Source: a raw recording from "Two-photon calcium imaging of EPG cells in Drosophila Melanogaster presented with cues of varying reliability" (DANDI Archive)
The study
The authors ask how the reliability of direction cues shapes the head-direction signal of Drosophila, and how cues are combined and learned. Head-fixed flies walk on an air-supported ball during two-photon imaging, with a visual stripe and/or wind as cues.

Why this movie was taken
It is one of many recordings, not chosen for its content, in which a closed-loop visual cue (moving with the fly's own turns) changes contrast every 200 s. Adult female, fly 2, 60D05/GCaMP7f. EPG compass neurons express GCaMP7f, brighter when calcium rises. The protocerebral bridge, a row of glomeruli whose two halves each map all directions, runs across the frame. Top: fluorescence, mean of 12 planes. Bottom: rise above each pixel's 20th percentile in this clip; leftover brain movement also shows there. Clip 0 to 59.46 s, 183 frames, about 0.33 s apart (3 volumes averaged). Darkness until 19.8 s, then dim stripe. Recorded cumulative heading: 0 at start, about -164 degrees and nearly constant 13.5-18 s, -368 at 21 s, -502 at 30 s, -432 at 51 s, -282 at 52.5 s, -400 at 58.5 s. Rotated 90 degrees, possibly mirrored; rigid in-plane motion correction, smoothed, fixed contrast; scale not recorded. Averaging planes hides depth.

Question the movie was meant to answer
How is EPG activity distributed along the bridge over time, and how does it relate to the fly's turning in darkness and with a dim stripe?

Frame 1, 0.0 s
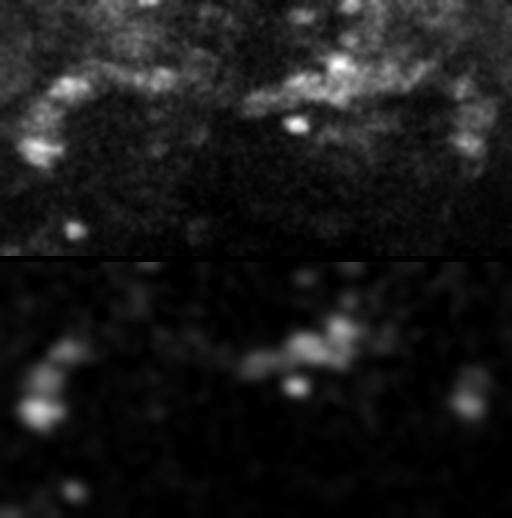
The EPG compass neurons are holding a heading signal in darkness. Each EPG neuron has its dendrites in one wedge of the ellipsoid body ring and sends its axon to one glomerulus of the protocerebral bridge. Work in other flies shows that recurrent excitation and broad inhibition keep one bump of activity on the ring. Self-motion input shifts this bump as the fly turns, and visual input through ring neurons anchors it to the scene. Because each half of the bridge maps all directions, one bump should appear as two matching peaks, moving the same way along the row. The experiment asks how well this signal follows turning without visual cues, and whether a dim stripe changes that.

GCaMP7f reports raised calcium at the outer end of one half, in the medial glomeruli of the other, and more weakly at that second half's outer end. Those three patches need not mean three headings: the map wraps, so the two ends of a half represent neighbouring directions, and one bump near the wrap point could light all three. The compact spots off the bridge are probably EPG cell bodies, some of them also active. One frame cannot show whether the bump is moving.

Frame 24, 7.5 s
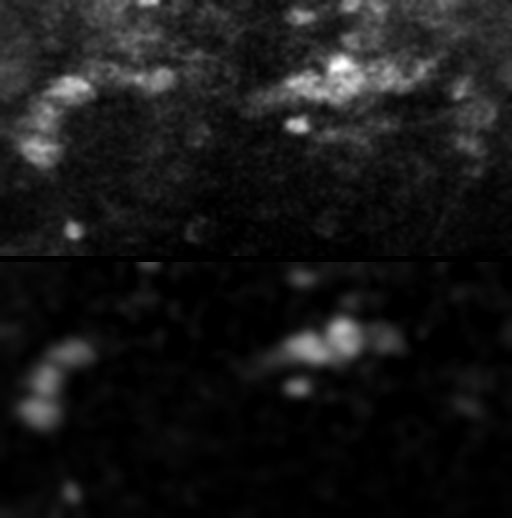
The compass neurons carry one bump that swings along the bridge and back in darkness as the fly turns one way and back, which favours the wrap-point reading of the three patches. By 2.6 s, activity in one half has moved from its outer end toward the midline, while in the other half it has moved from the medial glomeruli outward: the same direction along the row. That second half's outer-end patch fades as this happens, then returns by 3.9 s when both main peaks swing back, as expected if it belongs to the same bump. A smaller shift in the first direction has begun again by 7.5 s.

The excursion spans about 60 degrees, or one to one and a half glomeruli, with the return taking about 1.3 s. Recorded heading runs 0, -43, -33, +3, +9 and -37 degrees at 1.5 s steps, so the bump follows both the turn and its reversal, moving this way for negative turns. With no visual anchor, self-motion input is the likely driver, and drift alone explains the match poorly. The peaks are strongest at 2.6 s and weaker by 6.2 s; in other flies, EPG bump amplitude varies with turning speed (PMC5440168).

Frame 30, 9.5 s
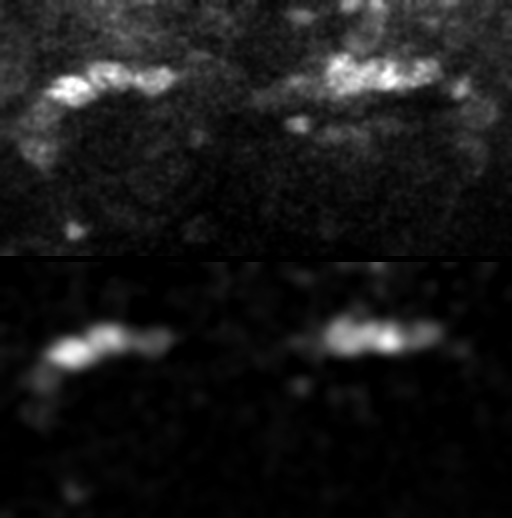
The single EPG bump keeps travelling in the direction it had started by 7.5 s, moving about one and a half glomeruli in both halves of the bridge. Activity leaves the outer end of one half for glomeruli nearer the midline, while in the other half it leaves the medial glomeruli for more lateral ones. This matched shift again fits one heading signal read out twice.

The movement is uneven: a quick step around 7.8 s, near-stasis until about 9.1 s, then a further advance. Recorded heading is uneven too, reaching -37 degrees at 7.5 s, still -38 at 9.0 s, then falling to -116 by 10.5 s, so the fly turned in bouts and the bump followed. Known from other flies, PEN neurons carry turning signals and push activity to neighbouring EPG neurons while inhibition suppresses those left behind. By 9.0 s the bump has run about 35 degrees ahead of the heading, so the match is approximate. With eight glomeruli per half, the whole shift is roughly 65 degrees.

The two probable cell bodies, one near each half, also dim by 9.5 s, as expected if their neurons serve directions the bump is leaving. Indicator decay probably prolongs the trailing edge.

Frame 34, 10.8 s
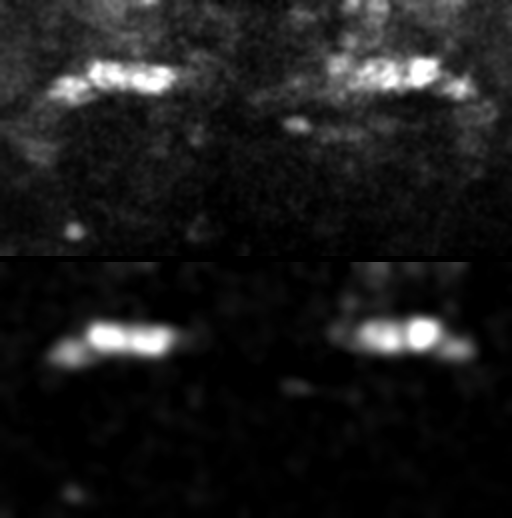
The compass bump pauses, then jumps about one glomerulus further in the same direction as the fly turns. Until 10.1 s the EPG peaks nearly stay in place and weaken slightly. By 10.5 s, calcium rises sharply in the glomeruli just ahead, nearer the midline in one half and more lateral in the other, and by 10.8 s these dominate while the trailing glomeruli fade.

Both halves step together, so the ring bump itself probably moved, by about 45 degrees if each half spans eight glomeruli. Recorded heading changes by -78 degrees between 9.0 and 10.5 s, so a turning bout accompanies the step. The peaks brighten as they move: in other flies, PEN input shifts the bump and EPG bump amplitude varies with turning speed. Passive drift explains this abrupt, turn-matched step poorly. The leading side rises faster than the trailing side decays, as expected from GCaMP7f kinetics.

Both probable cell bodies dim with the step, which again fits neurons serving directions the bump has left.

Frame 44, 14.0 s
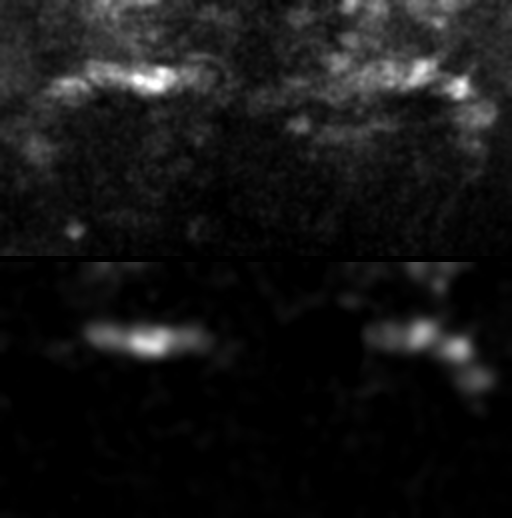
The compass bump holds, makes a last smaller advance, then weakens as the fly stops turning. Until 12.1 s, the EPG peaks stay within the same glomeruli, apart from a slight wobble at 11.8 s. From then to 13.4 s, calcium shifts about half to one glomerulus further the same way: toward the midline in one half, while two glomeruli at the outer end of the other brighten and the trailing ones fade. The fly turns by -50 degrees between 12.0 and 13.5 s, which accounts for the step.

By 14.0 s, both peaks dim while staying in place. Recorded heading is nearly constant from 13.5 s, so this probably reflects loss of turn-related drive, leaving recurrent excitation to hold a weaker bump. In other flies, EPG activity also falls when the animal stands still.

Since about 6 s the bump has travelled nearly four glomeruli, or about 170 degrees. Recorded heading changes by -172 degrees from 6.0 to 13.5 s, and each bout is matched by a bump step, supporting self-motion over drift as the main driver in darkness.

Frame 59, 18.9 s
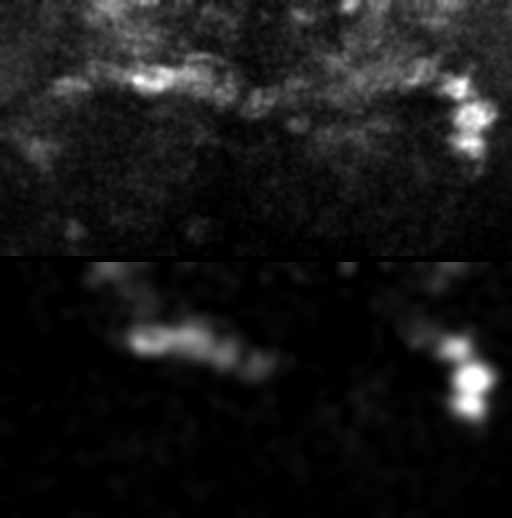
The compass neurons hold one heading in darkness for over four seconds, then the bump leaps on as the fly starts turning again. From 14.0 to 18.3 s the EPG peaks stay in the same glomeruli while recorded heading is nearly constant until 18 s. Calcium sinks to a low near 16.3-16.7 s and partly recovers, with the bump wandering by no more than about 20 degrees. This steadiness supports recurrent excitation storing the heading, and further weakens passive drift as the cause of the earlier movements.

By 18.9 s, activity surges at the outer end of one half and spreads toward the midline in the other, the same direction as before. The shift, about one glomerulus within 0.6 s, fits the negative turn of 97 degrees recorded between 18.0 and 19.5 s. The stripe is still off, so self-motion input, probably through PEN neurons, is the likely driver.

The match between halves is imperfect: the peak spreading toward the midline is weaker and broader, its trailing glomerulus still bright. Indicator decay probably contributes, and unequal turning drive to the two halves is possible.

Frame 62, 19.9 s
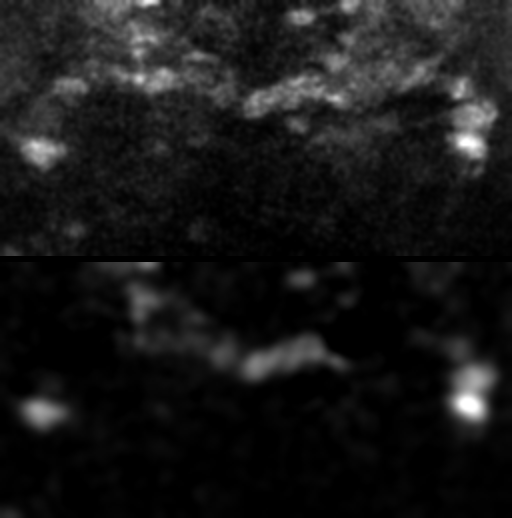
The compass bump keeps travelling and crosses the wrap point of the bridge map while the fly is probably still turning. At 19.3 s, trailing glomeruli fade in the half whose peak is moving toward the midline, and in the other half the outermost glomerulus catches up with its neighbour. By 19.6 s, calcium rises at the outer end of the first half and in the medial glomeruli of the second, where each peak should re-enter. Both re-entries appear together, strongly supporting one heading signal over separate bumps.

The pattern again resembles 0 s, though the second half's outer end is still strongest. The bump has therefore probably almost circled the ring, consistent with recorded heading reaching -368 degrees by 21 s, so self-motion updating has been fairly accurate. The crossing starts before the stripe appears at 19.8 s, so the stripe did not trigger it. Peaks are broad and unequal, probably from fast movement and slow indicator decay.

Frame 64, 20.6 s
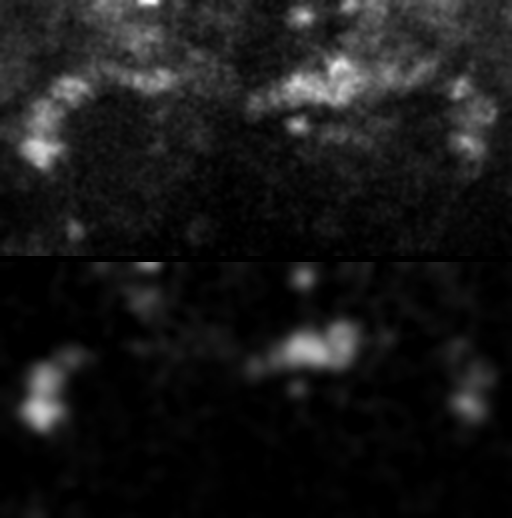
The EPG bump completes its passage through the wrap point and keeps moving the same way because the fly is still turning. In the second half, the outer-end peak that dominated at 19.9 s fades sharply by 20.3 s and further by 20.6 s, while calcium in the medial glomeruli strengthens and advances laterally. In the first half, weak activity near the midline disappears as the outermost glomerulus stays bright and its neighbour joins it. The handover is graded, so old and new peaks briefly coexist, probably partly through slow indicator decay.

The advance is roughly one and a half glomeruli, about 65 degrees, in 0.7 s, during a recorded turn of -106 degrees between 19.5 and 21.0 s. A full lap agrees with the recorded heading of -368 degrees at 21 s.

The dim stripe is now on, but the bump continues without a visible jump or reversal. Self-motion input probably still dominates, though the stripe's turning with the fly could support the same movement. A probable cell body beside the midline also brightens at 20.6 s, a tentative match to the returning bump.

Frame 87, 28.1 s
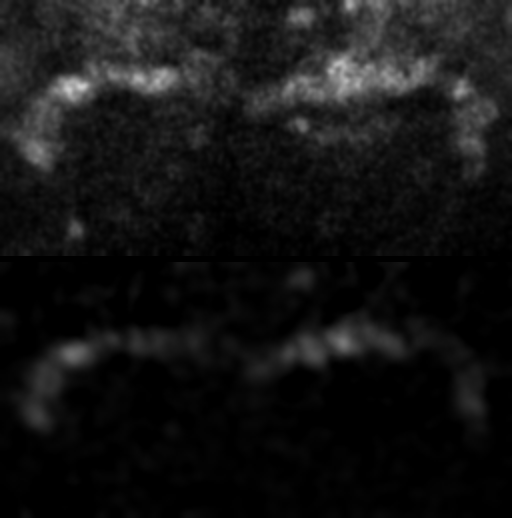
The EPG bump stops advancing, then swings back across the wrap point further than the fly is recorded to turn, before coming forward again. By 21.9 s calcium has risen on the lateral side of the second half's medial peak while that half's outer end fades. By 23.2 s the outer end is bright again, and by 24.2 s the medial peak has retreated toward the midline, a swing of about 60-70 degrees. Recorded heading barely changes meanwhile (-368 at 21.0 s, -357 at 22.5 s, -355 at 24.0 s), so a turn explains the retreat poorly unless a brief one fell between samples. Drift, or a pull from the newly lit stripe, is possible.

The fly turns by -52 degrees between 24.0 and 25.5 s, but the bump follows late, regaining its 21.9 s position only by 26.8 s, with weaker peaks. Two probable cell bodies near the midline follow different phases, one brightest when the bump is back, the other when it is forward, as expected of EPG neurons with different preferred directions.

At 28.1 s activity is weak and spread along both halves, strongest slightly further forward, although heading moves back by 39 degrees between 27.0 and 28.5 s. The fading begins by 27.4 s, while the surrounding tissue still looks unchanged, so axial brain movement alone is an unlikely cause; weaker bump stability or a turn blurred by GCaMP7f decay could contribute.

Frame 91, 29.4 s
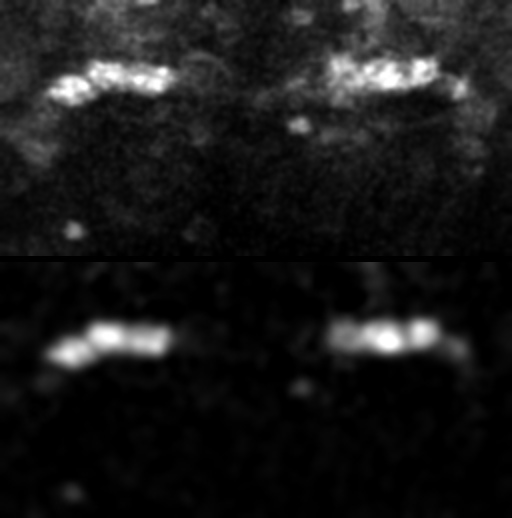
The compass network pulls its weak, spread-out activity back into one strong EPG bump as the fly makes a large negative turn, and the bump re-forms further along in that direction. Until 28.7 s the EPG neurons stay dim, with calcium favouring one glomerulus in each half. By 29.1 s activity surges in about three neighbouring glomeruli per half, and by 29.4 s the strongest lies about one glomerulus ahead, nearer the midline in the first half and more lateral in the second.

The first half's outer end and the second half's medial glomeruli fade meanwhile. This opposite change argues against brain movement alone and fits recurrent excitation sharpening the bump while inhibition silences other directions. Heading changes by -133 degrees between 28.5 and 30.0 s, so renewed turning drive probably triggered it.

Since 20.6 s the bump has advanced roughly two to three glomeruli net, or about 120 degrees, close to the -134 degrees recorded from 21 to 30 s. The compass therefore returns near the tracked heading after the poor match of the preceding seconds. Self-motion and the dim stripe could both contribute. Both probable cell bodies, near the midline and lateral, brighten too.

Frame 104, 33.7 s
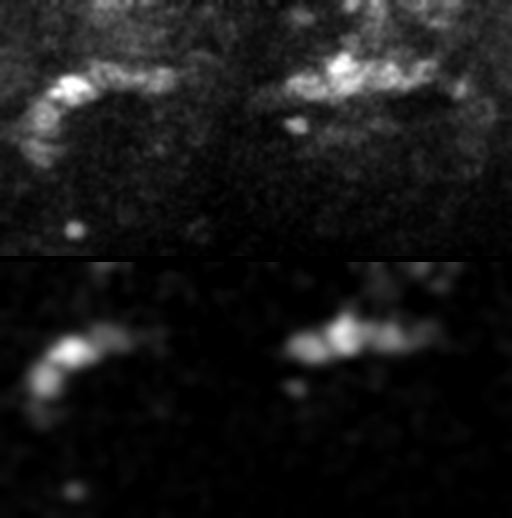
The EPG bump makes a slight further advance, holds for about two seconds, then swings back in a fast reversal. By 30.7-31.4 s the more lateral glomerulus becomes the strongest in the second half, while the glomerulus on its midline side fades. In the first half, the same three glomeruli stay lit through 33.0 s. Recorded heading also holds, at -502 degrees at 30.0 and 31.5 s and -480 at 33.0 s.

Between 33.0 and 33.7 s calcium surges at the first half's outer end and in the second half's medial glomeruli, as the glomeruli just left fade. The matched shift is about one and a half glomeruli (65 degrees). The fly does turn in the positive direction, which would act through the opposing set of PEN neurons, but heading changes by only +28 degrees from 33.0 to 34.5 s. The bump therefore retreats further than recorded turning predicts, unless a larger brief turn fell between samples; a correction by the dim stripe remains possible. Lingering signal in the abandoned glomeruli fits GCaMP7f decay.

Both probable cell bodies dim by 31.4 s and are bright again at 33.7 s, suggesting that their neurons prefer directions behind the advanced bump.

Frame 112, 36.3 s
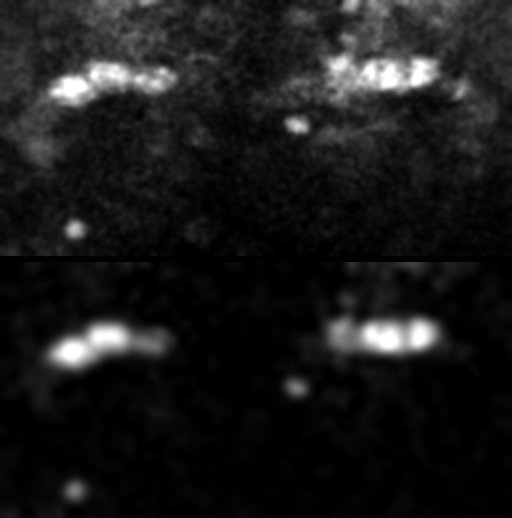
The EPG bump holds its reversed position for about 1.6 s while weakening, then strengthens and swings forward again. Through 35.3 s calcium stays at the first half's outer end and in the second half's medial glomeruli, dimmest near 35.0 s. As in the earlier standstill, recurrent excitation probably held a weaker bump.

By 35.9 s the bump has stepped toward the midline in the first half and laterally in the second, and by 36.3 s the leading glomeruli brighten strongly while those behind fall silent. This shift of about one to one and a half glomeruli (roughly 60 degrees) largely undoes the reversal. Recorded heading changes by -36 degrees from 34.5 to 36.0 s, so a renewed negative turn, acting through PEN neurons, probably drove at least part of it; a contribution from the dim stripe remains possible.

Both probable cell bodies are brightest at 35.3 s, while the bump is back, and fade as it advances, though slowly enough to remain visible at 36.3 s. This fits a preference for directions behind the advanced bump, with somatic calcium decaying slowly.

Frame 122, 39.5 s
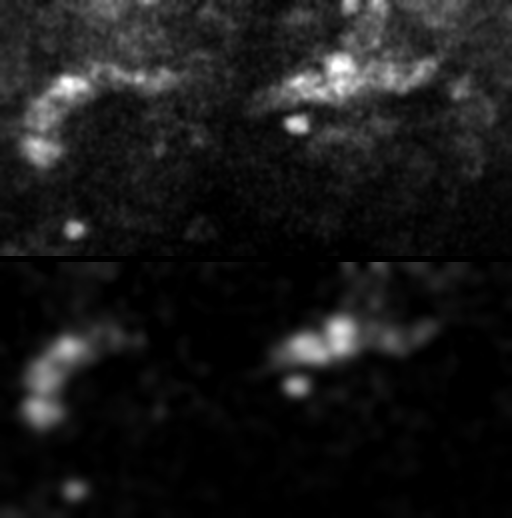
The EPG bump holds its advanced position, makes a brief backward swing, then reverses fast. From 36.3 to 37.2 s the peaks stay within nearly the same glomeruli. By 37.9 s calcium shifts up to one glomerulus toward the outer end in the first half and toward the midline in the second, but by 38.6 s the bump is back, so the network can move a heading estimate and restore it within about a second.

Between 38.9 and 39.5 s the same shift recurs, larger: about one and a half glomeruli (60 degrees). The lit glomeruli are dimmer and spread over about three at the first half's outer end, probably because the bump is still moving and GCaMP7f decays slowly. Recorded heading drifts slowly positive, from -488 degrees at 36.0 s to -446 at 40.5 s. Its direction fits the net retreat, driven through the opposing PEN neurons, but only +17 degrees falls between 39.0 and 40.5 s, so either quick turns fell between samples or the bump moved further than the fly. A correction by the dim stripe remains possible.

The midline cell body fades while the bump is forward and brightens with each backward swing, the lateral one more weakly, again as expected if their neurons prefer directions behind it.

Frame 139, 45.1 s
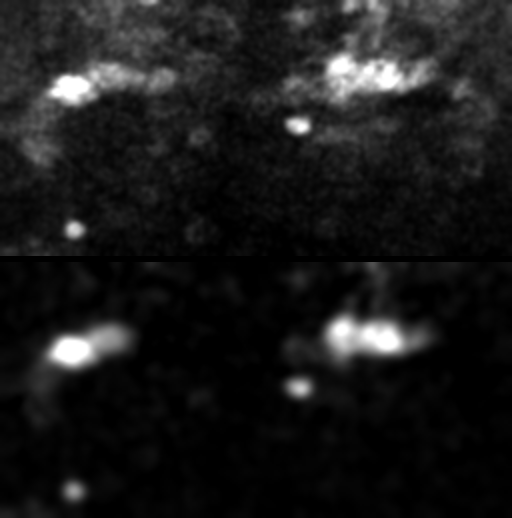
The EPG bump swings forward, back and forward again under the dim stripe, each leg taking one to two seconds. By 41.5 s calcium strengthens toward the midline in the first half and laterally in the second. By 43.1 s it has retreated about one and a half glomeruli (65-70 degrees), far enough to relight the second half's outer end, as expected near the wrap point. By 45.1 s both forward peaks are strong again and that outer end is silent.

Recorded heading alternates the same way, from -446 degrees at 40.5 s to -457 at 42.0 s, -439 at 43.5 s and -487 at 45.0 s. The fly therefore turned back and forth, with opposing PEN populations probably driving the bump, although the bump swings further than these sparse samples show. Brief turns between samples or correction by the stripe could explain the excess. The bump is again brighter forward than back, perhaps because turning drive or GCaMP7f expression is unequal.

A compact spot, probably another EPG cell body, brightens only around the backward extreme, suggesting a preferred direction near the wrap point. The midline cell body stays bright through both forward and backward swings, so its neuron is probably tuned broadly to this range of directions.

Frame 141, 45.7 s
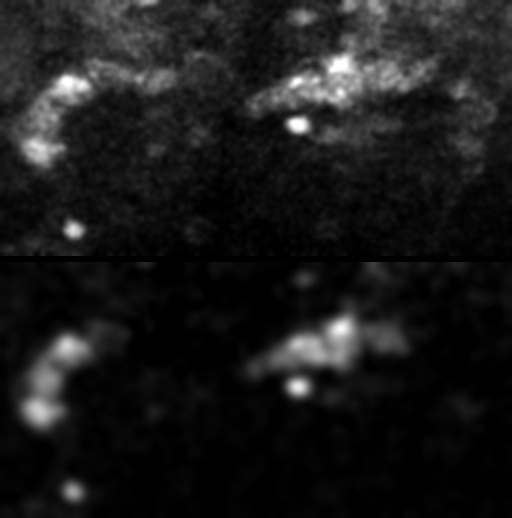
The EPG bump reverses again almost at once, sliding back toward the wrap point within 0.6 s. By 45.4 s calcium rises in the outer-end glomeruli of the first half and the medial glomeruli of the second, while the most advanced glomeruli in both halves already fade. By 45.7 s the strong forward peaks have given way to dimmer activity over about three glomeruli per half, centred roughly one to one and a half glomeruli (45-70 degrees) further back.

A fast positive turn, driven through the opposing PEN population, is the likely cause: recorded heading changes by +54 degrees between 45.0 and 46.5 s, close to the bump's shift. The stripe turns with the fly and could support the same movement. The breadth probably reflects old and new positions overlapping through GCaMP7f decay. The second half's outer end is still almost silent, so the bump has not returned as far as at 43.1 s.

The midline cell body brightens slightly and the lateral one holds steady, so neither settles its preferred direction.

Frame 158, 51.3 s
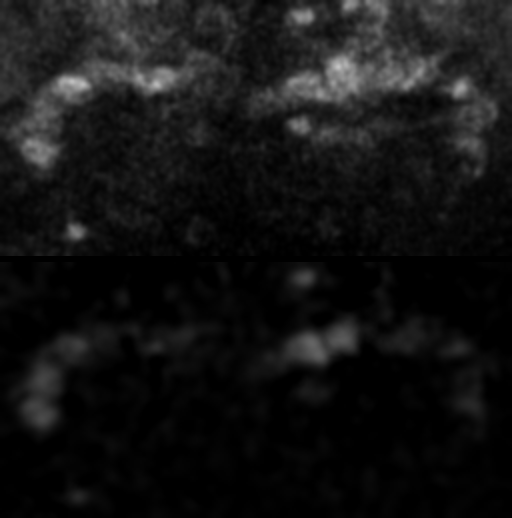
The compass network holds one heading with a brief forward nudge, then the EPG bump loses amplitude and begins to flatten. Until 47.7 s the peaks stay within nearly the same glomeruli. By 48.4 s calcium surges about half a glomerulus further forward in both halves, and by 49.3 s the bump has mostly slid back. Recorded heading shows the same small turn and reversal, from -433 degrees at 46.5 s to -453 at 48.0 s and -411 at 49.5 s.

From 49.3 s activity sinks, first in place and then slipping back. By 51.3 s only weak peaks remain, with a faint rise elsewhere along both halves, including the second half's outer end. As at 28.1 s, reduced turning drive or a large turn just starting could explain this: heading changes by +150 degrees between 51.0 and 52.5 s. Both probable cell bodies also fade, so axial brain movement may contribute.

From 30 to 49.5 s the bump moves back about 85 degrees, close to the recorded +91. As it weakens it retreats a further 30 degrees by 51.0 s while the fly turns 21 degrees the other way, so the weak bump no longer follows turning closely. Self-motion and stripe cannot be separated.

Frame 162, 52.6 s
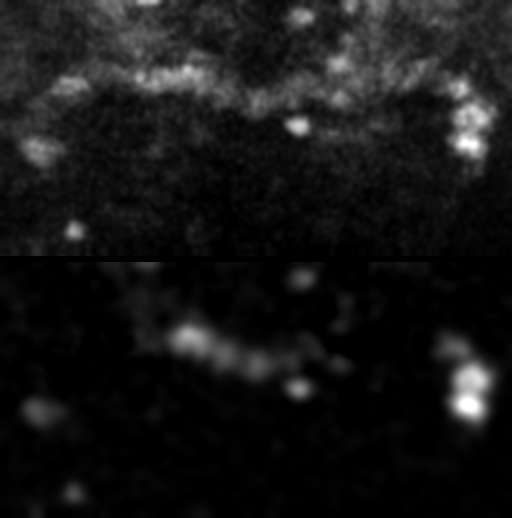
The EPG bump re-forms, then races backward across the wrap point as the fly makes its large positive turn. At 51.6 s the peaks strengthen and sit about half to one glomerulus further forward, so the flattening at 51.3 s was probably not the start of this turn. By 51.9 s the bump has reversed and the second half's outer end lights up. By 52.3 s the first half's medial glomeruli join in, and by 52.6 s these two re-entry sites dominate while the glomeruli left behind fade.

The bump moves about three glomeruli (135 degrees) in about a second, measured from the 51.6 s position. Recorded heading changes by +150 degrees between 51.0 and 52.5 s. From 51.0 s the net bump shift is only about 90 degrees, because the weak bump already lagged the heading; the fast swing brings it back into register. This is strong support here for backward shifts accompanying positive turns, as opposing PEN input would produce, although the stripe turns with the fly and could contribute. The second half's outer end is far brighter than its partner peak, so backward positions are not inherently dimmer; unequal turning drive or expression could explain the imbalance. Activity trailing across the midline fits GCaMP7f decay.

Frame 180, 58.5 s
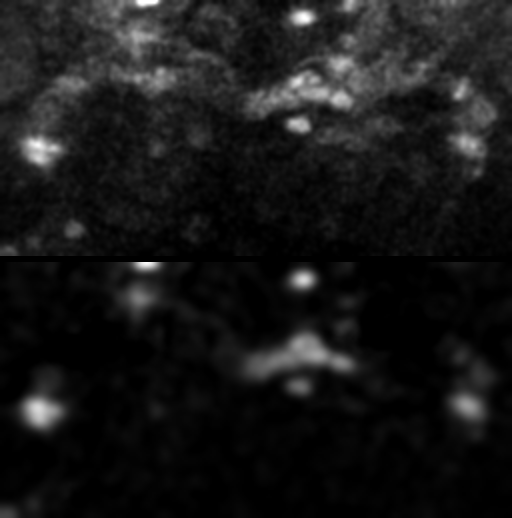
The EPG bump swings forward, reverses, then crosses the wrap point forward again as the fly makes a net negative turn, and it ends lagging the heading. By 54.6 s calcium rises at the first half's outer end and in the second half's medial glomeruli, but by 55.5 s both re-entry sites fade while the second half's outer end and the first half's medial glomeruli regain strength. By 58.5 s these are in turn weak or nearly silent, and activity has passed to the re-entry sites.

The reversal between 54.6 and 56.2 s spans about 65 degrees, yet recorded heading changes by only +10 between 54.0 and 55.5 s and is negative again by 57.0 s, so a turn accounts for little of it unless a brief one fell between samples. The final forward swing, about 80 degrees from 55.5 to 58.5 s, matches the recorded -81. Overall the bump advances only about 60 degrees while the fly turns -118.

The bump is therefore about 60 degrees further behind the heading than at 21 s, so the network has not kept one fixed offset. Self-motion errors, an imperfect pull from the dim stripe, or both could explain this.

Outer-end peaks outshine their medial partners during swings either way, so expression or anatomy explains the imbalance better than unequal turning drive.

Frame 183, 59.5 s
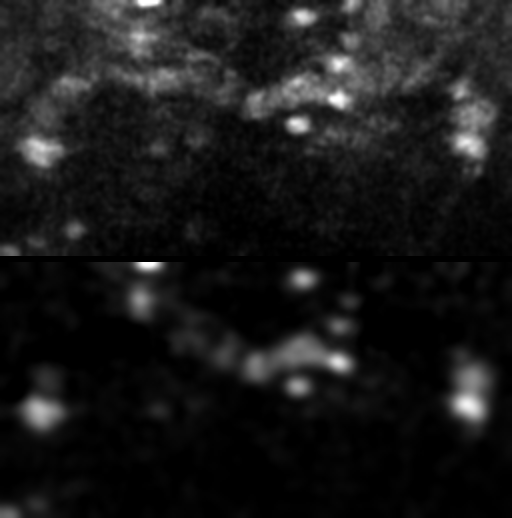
The EPG bump edges forward, then starts back across the wrap point as the clip ends, probably because the fly begins another positive turn. Through 59.1 s, calcium strengthens beside the first half's outermost glomerulus and on the lateral side of the second half's medial peak, while that half's outer end weakens. By 59.5 s, that outer end and its neighbour surge, weak activity appears in the first half's medial glomeruli, and both forward peaks fade.

The backward shift is probably half to one glomerulus, too early to measure well. Opposing PEN input is the likely driver, but no heading is given after 58.5 s, so a stripe correction remains possible. One compact spot beside the second half's medial peak stays bright, against the shift; it may be a cell body or slow decay.

Across the clip, one bump tracks turning closely in darkness and more loosely under the dim stripe. Self-motion alone can therefore move it, while the stripe's own contribution stays unresolved.

